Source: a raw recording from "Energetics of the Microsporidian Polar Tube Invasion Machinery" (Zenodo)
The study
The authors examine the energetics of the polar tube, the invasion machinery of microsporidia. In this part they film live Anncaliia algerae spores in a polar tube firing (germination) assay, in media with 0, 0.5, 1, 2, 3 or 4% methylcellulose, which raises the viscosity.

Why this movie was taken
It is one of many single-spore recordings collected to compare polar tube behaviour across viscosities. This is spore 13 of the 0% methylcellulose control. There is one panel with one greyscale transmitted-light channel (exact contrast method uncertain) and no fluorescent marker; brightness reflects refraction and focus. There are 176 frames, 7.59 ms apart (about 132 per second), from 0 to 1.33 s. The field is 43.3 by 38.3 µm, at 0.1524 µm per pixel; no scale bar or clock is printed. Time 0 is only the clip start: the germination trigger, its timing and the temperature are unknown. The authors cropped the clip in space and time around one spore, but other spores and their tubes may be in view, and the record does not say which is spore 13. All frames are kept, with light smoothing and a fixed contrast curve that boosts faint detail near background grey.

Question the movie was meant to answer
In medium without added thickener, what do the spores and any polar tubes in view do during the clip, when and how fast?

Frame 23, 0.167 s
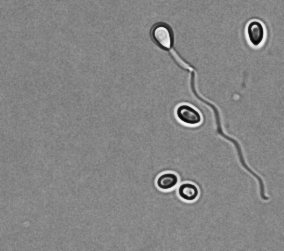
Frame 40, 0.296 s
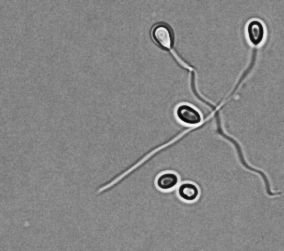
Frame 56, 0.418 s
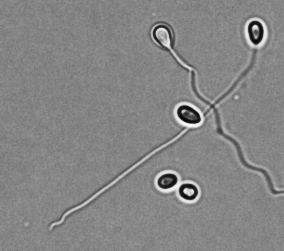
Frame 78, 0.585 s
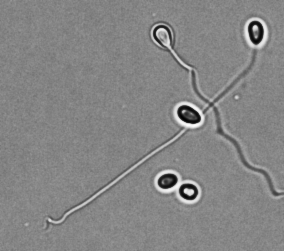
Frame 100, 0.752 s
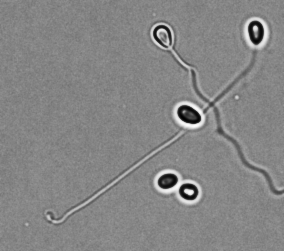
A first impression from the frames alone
Already everted shaft swings sideways, reverses, then swings back while the tip slows and kinks. Seen: the crossing point with the older tube shifts by roughly 1 µm toward the older spore between 0.304 and 0.342 s. It returns close to its earlier position at 0.380 s, then drifts back through 0.418 to 0.456 s and stays there. The notes describe only a one-way shift until the tube overlaps its neighbour. Established: at this scale inertia is negligible, so a passive shaft should not ring; a reversal needs a change in the sign of the force or stored elastic stress. Inference: the slowing tip, which lays down kinks in the same interval, may alternately load and unload the shaft through buckling, contact with glass, or a pressure fluctuation. This would be a mechanical readout of drive at the end of firing.

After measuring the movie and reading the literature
Fired tube bows, reverses, then slowly straightens
Just after a microsporidian spore shoots out its infection tube, the part already laid down straightens, bows back sideways by almost a micrometre within about 40 milliseconds, and then slowly straightens again; why it does so was not tested.

A microsporidian polar tube is thought to grow by turning inside out at its tip, so the part already laid down should lie still. In this 0% movie it does not. What moves it was not tested: there is no pressure or force signal, tip tracking failed in the replicate, and axial shortening was unresolved.

After the second spore fires, the stretch between that spore and its neighbour first straightens, moving about 0.8 um toward the older spore by frames 44-45. It bows back by the same amount over frames 46-50 (roughly 40 ms), then straightens with a time constant near 48 ms, settling by about frame 80. Noise there is near 0.01 um. Unfired spores are still to 0.02 um, the older tube does not visibly follow, and focus drifts one way only. Motion is small at the spore, largest mid-stretch, and about 0.1 um beyond the unfired spore. So the observation holds, with timings refined. It is one bow and one recovery, not ringing.

The reversal appears in 3 of 6 movies. Control spore 8 shows the same order: 0.44 um back over frames 35-47, then a 1.2 um slow return. The 0.5% spore reverses with larger folding. Control spore 7 has only an early zigzag near its base, and the 2% and 3% spores drift without a sharp reversal. One spore per thickened medium cannot show a viscosity effect.

The tip offers a possible cause. It slows to 28-44 um/s at frames 47-49 while the shaft bows, and rebounds to 63-85 um/s at 50-52 as it turns. Small distal bends also grow at frame 50. This would fit end resistance bowing the shaft and release letting it recover. But it is one dip in one movie. The tip is just as slow at frames 53-59 while the shaft keeps straightening, bowing starts before the minimum, the first swing straightens the shaft during strong deceleration, and spore 8's steepest fall does not match a stall. A dip in internal drive, contact with neighbours, or out-of-plane motion seen in projection could look similar. I give end-load about 0.4.

The nearest paper, the source (PMC10942582), analyses tube length, speed and energy; its eversion models have only the tip moving against the medium, and searched passages mention no sideways shaft motion. Related papers describe extension, stasis, hooks and shortening; everting robots buckle under end load. What remains new is the measured reversal, within open literature searched and partly read. Sub-pixel tip and shaft tracking in isolated 0% spores would test the cause.

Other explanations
1. Drop and return of internal drive, slackening then re-tensioning the tube: could also give a tip dip, bow and rebound. No marker; firing-spore mean brightness stays 134.5-136.1, frames 40-60, which is a weak test. About 0.2.
2. Snag and release at the older tube or unfired spore, which the shaft passes: the older tube is not visibly displaced, but it was not tracked, and spore 8's tube also passes a spent spore. About 0.2.
3. Out-of-plane motion: a curved shaft rotating or rising in 3D would project as a sideways reversal, and an out-of-plane tip would look slow. Proximal contrast changes during swing 1, so depth does change; no z data. About 0.1. Real motion, different cause.
4. Release of curvature frozen in at eversion, or later shortening: fits the final straightening, not the reversal alone. About 0.05.
5. Focus, stage drift, flow or older-tube motion: fiducials and older tube do not follow. <0.05.

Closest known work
Nearest: PMC10942582 (opened, passages). Same assay and data; length kinetics only; shaft behind the tip treated as stationary in its eversion models. Left as new: the measured bow-reversal-recovery of the laid-down shaft, in 3 of 6 movies.
PMC7526891 (opened, passages): A. algerae extension, static phase, cargo emergence, about 3% shortening, hooked ends. Close to the late straightening; no sideways reversal in passages read.
PMC10931468 (opened, passages): triphasic firing in V. necatrix with shortening; no lateral motion in passages read.
PMC10468886 and PMC10381864 (opened, passages): reviews; elastic or flexible tube, J-shaped hook, shortening.
PMC7805729 (opened, passages): everting soft robots bend or buckle when retracted or grown into obstacles. Same mechanical principle, engineered, no there-and-back swing in passages read.

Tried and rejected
- Axial sliding of the distal shaft: first version faulty (template not detrended, shift hit the bound); corrected version disagrees between windows. Unresolved.
- Full-tube arc length was not measured.
- Geodesic tip tracking in spore 8 gave impossible jumps; correlations there are near zero and meaningless. The simpler track is also noisy; it shows dips near frames 39 and 44-46 that suit the tip account and a fast tip at 37-38 that does not. Neither is used as support.
- Negative-speed points after frame 57 in the main movie are segmentation losses. Not used.
- Bead fiducial: failed.
- Spore brightness as a drive marker: no step at the reversal.
- First kymograph lines in spores 7 and 8 missed the tube; redone.
- No stiffness was derived: wall drag and tube radius are unknown here.
- Processing: measurements use every frame with no time averaging; the archive's light smoothing and contrast curve and my averaging over three adjacent lines cannot move a line there and back by 5 px.
- All tool calls were used, so missing tests could not be run after review.

